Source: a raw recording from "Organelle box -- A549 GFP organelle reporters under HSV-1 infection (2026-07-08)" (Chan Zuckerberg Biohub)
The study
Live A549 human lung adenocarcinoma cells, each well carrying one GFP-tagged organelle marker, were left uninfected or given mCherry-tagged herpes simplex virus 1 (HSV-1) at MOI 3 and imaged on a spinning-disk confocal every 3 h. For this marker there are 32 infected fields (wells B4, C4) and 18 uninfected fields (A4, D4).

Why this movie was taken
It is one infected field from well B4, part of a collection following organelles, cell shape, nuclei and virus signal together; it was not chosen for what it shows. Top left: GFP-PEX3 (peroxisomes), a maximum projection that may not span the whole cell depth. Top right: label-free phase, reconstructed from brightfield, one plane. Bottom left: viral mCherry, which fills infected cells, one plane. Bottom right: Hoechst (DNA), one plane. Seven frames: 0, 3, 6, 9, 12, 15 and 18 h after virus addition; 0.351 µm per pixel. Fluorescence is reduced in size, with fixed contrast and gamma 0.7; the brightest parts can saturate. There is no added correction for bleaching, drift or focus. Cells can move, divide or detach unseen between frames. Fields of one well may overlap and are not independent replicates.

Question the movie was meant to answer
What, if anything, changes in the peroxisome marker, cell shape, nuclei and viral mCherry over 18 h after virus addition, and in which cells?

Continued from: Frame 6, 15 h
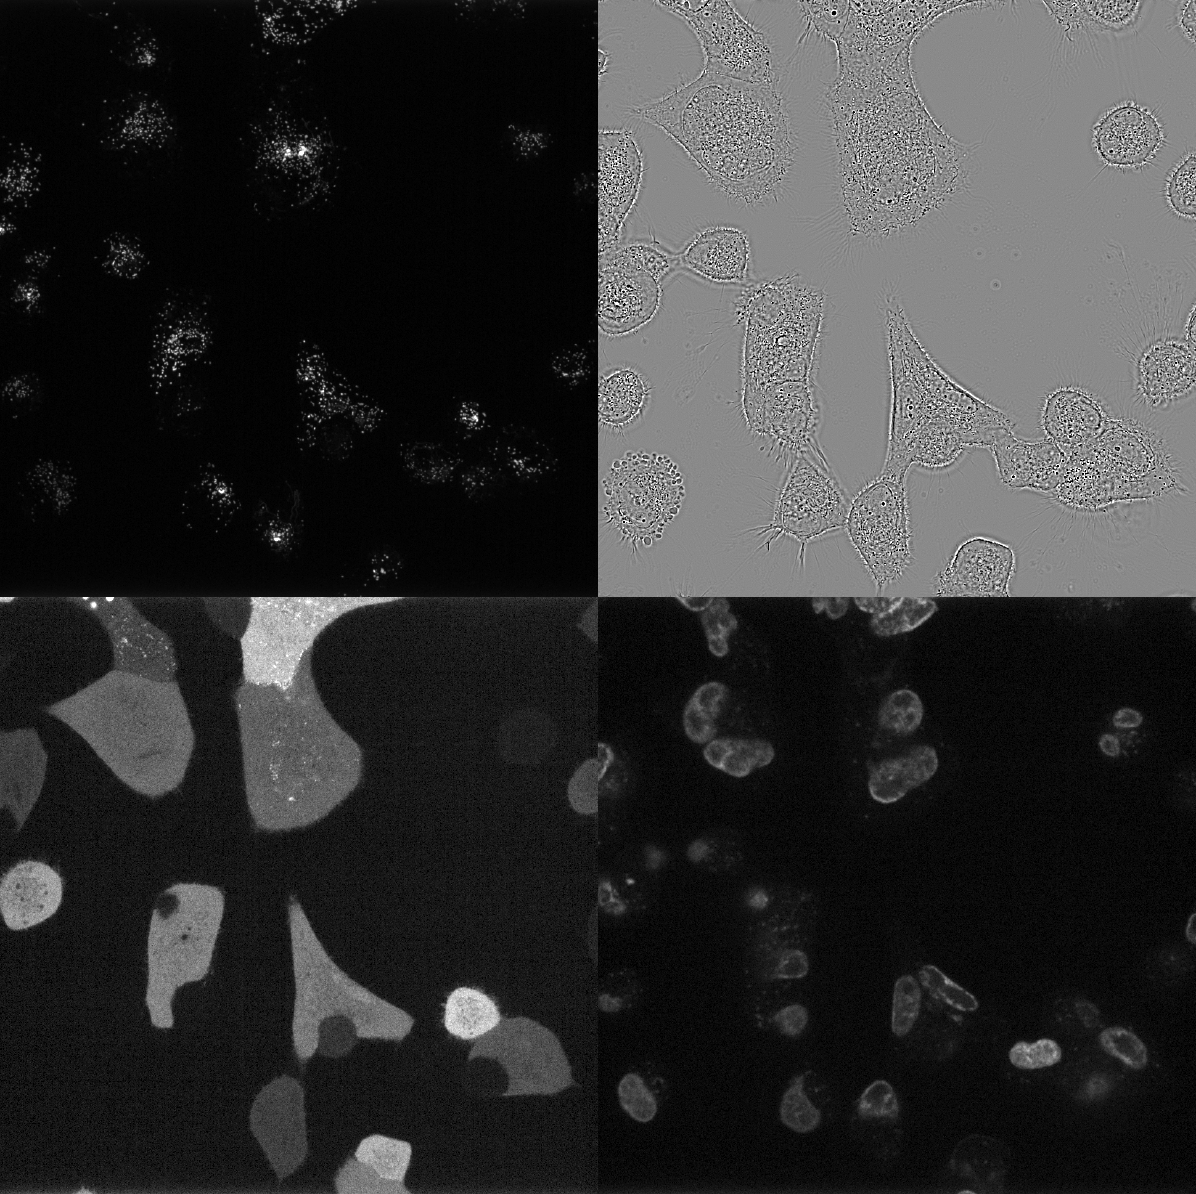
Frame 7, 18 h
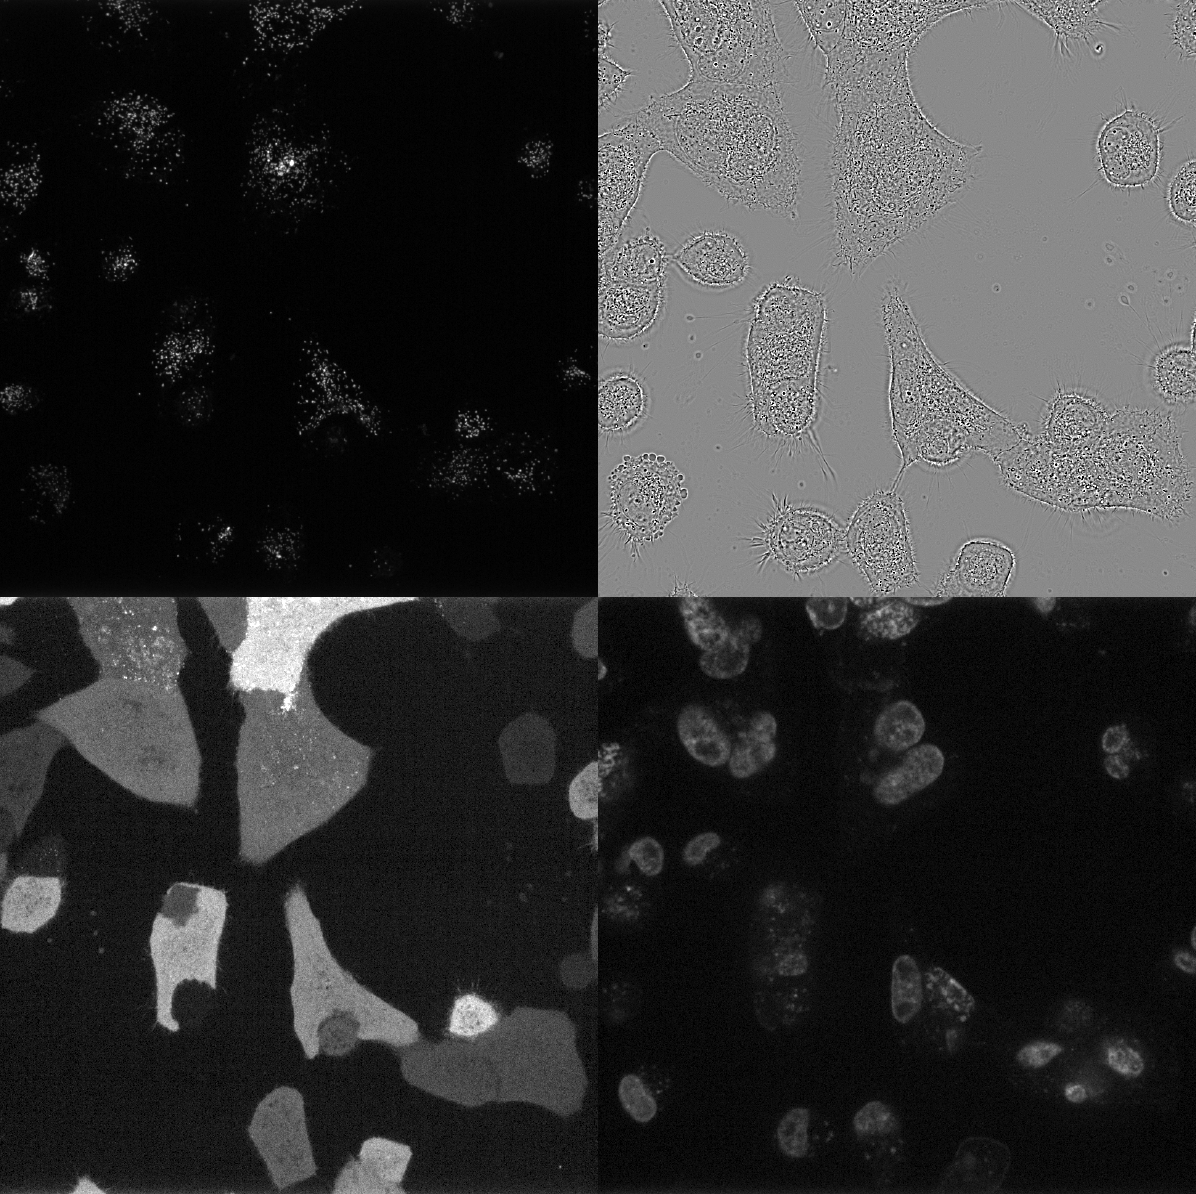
Viral expression is still recruiting new cells at 18 h. The right-hand cell, barely above background at 15 h, is now clearly mCherry-positive, several faint cells have appeared near the edges, and the cell in the fork's notch has brightened. The upper-edge cell pushes an intensely bright tongue onto its polygonal neighbour, yet the border stays sharp, so this is probably overlap rather than fusion.

In the lower-right group, mCherry now extends through a previously dark neighbour at similar intensity, while the original cell dims by roughly a tenth. Fusion with dilution would fit, but a faint internal seam leaves separate late onset possible.

One fork nucleus and one upper-edge nucleus have changed from rim-stained to speckled, suggesting further chromatin disruption, while the other fork nucleus keeps its rim. The central polygonal nuclei look more even, which focus could explain.

Adhesion changes diverge: the central polygonal cell and lower-right group spread, while an mCherry-dark lower cell rounds up and separates from the cell above. The mCherry-dark blebbing cell persists with its nucleus, but its PEX3 signal is about half that at 9 h.

Peroxisomes remain discrete, with the central polygonal cell's foci still clustered. Across the field only about a third of the starting PEX3 signal and half the detectable puncta remain, more than the loss of cells explains. Uninfected fields kept at least 85% of their signal and gained puncta. The loss is infection-associated yet strongest in mCherry-dark areas.

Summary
HSV-1 delivers its genome to the nucleus and is known to rebuild that nucleus for viral replication while weakening cell adhesion. These A549 cells started as a nearly confluent sheet with peroxisomes mostly beside their nuclei. The sheet was still spreading at 3 h, but by 6 h it was retracting and leaving fibres behind. Viral mCherry appeared in one cell at 6 h, in several at 9 h and in about a dozen by 12 h, and new cells were still turning positive at 18 h. This asynchrony probably reflects differences in effective viral dose, host-cell state or secondary spread.

From 9 h, positive cells showed chromatin pressed to the nuclear rim around voids, probably displaced by viral replication compartments. At 15–18 h the sheet had become islands of flat polygonal cells beside small rounded ones, and some positive cells held mCherry puncta. At least two rim-stained nuclei turned speckled by 18 h. Peroxisomes remained discrete puncta, but from 6 h the GFP-PEX3 signal fell steadily, to about a third of its start.

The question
The movie and its controls answer much of this. Viral mCherry clearly rises cell by cell (6–18 h). Nuclear change is well supported in several positive cells (9–15 h), although single-plane Hoechst, fading and focus limit comparison. Retraction is widespread from 6 h: covered area falls from about 96% to 61–65% by 12–18 h in this field. All three infected fields examined retract, two of them later, while three uninfected ones stay confluent or spread. It includes mCherry-dark cells, and some positive cells spread further, so cell shape does not follow reporter level.

Total PEX3 signal fell by 62–66% in the three infected fields and detectable puncta by about a third to a half. Uninfected fields changed by −15% to +42% and gained puncta. Cell loss explains only part. The loss is steepest over mCherry-dark areas, while flat positive cells keep more, so it goes with infection of the well rather than reporter level. Rounding and the limited projection depth could hide some peroxisomes. Other work reports that HSV-1 increases peroxisome biogenesis (PMC9366835), so less tagged PEX3 need not mean fewer organelles. The 3 h gaps prevent secure tracking of every cell.

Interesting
1. Cells retracted and PEX3 signal fell before most detectable mCherry, and one mCherry-dark cell blebbed at 12–18 h while keeping its nucleus and losing about half its PEX3 signal from 9 h. Early viral effects such as host shutoff, blocked late expression or a response to neighbours could explain this. Infection association is well supported, the mechanism uncertain. Test with ICP4 staining, UV-inactivated virus, a vhs-null virus and an endogenous peroxisome marker such as PMP70.

2. The central polygonal cell held two nuclei and two bright peroxisome foci at 9 h, where two separate cells of about the same combined PEX3 signal had been nearby at 6 h. The foci lay close together between the nuclei from 12 h, while its border with the brighter upper-edge cell stayed sharp. Selective fusion followed by centrosome gathering is possible, with moderate confidence, since identity across 3 h is not certain. Test with mixed cytoplasmic labels, centrosome and microtubule markers, and glycoprotein B mutants.

3. Hoechst puncta lie outside nuclei, around mCherry-dark cells at 9 h and conspicuously in positive cells at 15–18 h. Uninfected fields show similar puncta, in one already at 0 h, and more by 18 h, so infection is not needed for them. Lysosomal dye, mitochondrial DNA or mycoplasma are likelier than viral DNA alone. Test with LAMP1 and TFAM staining and mycoplasma PCR.

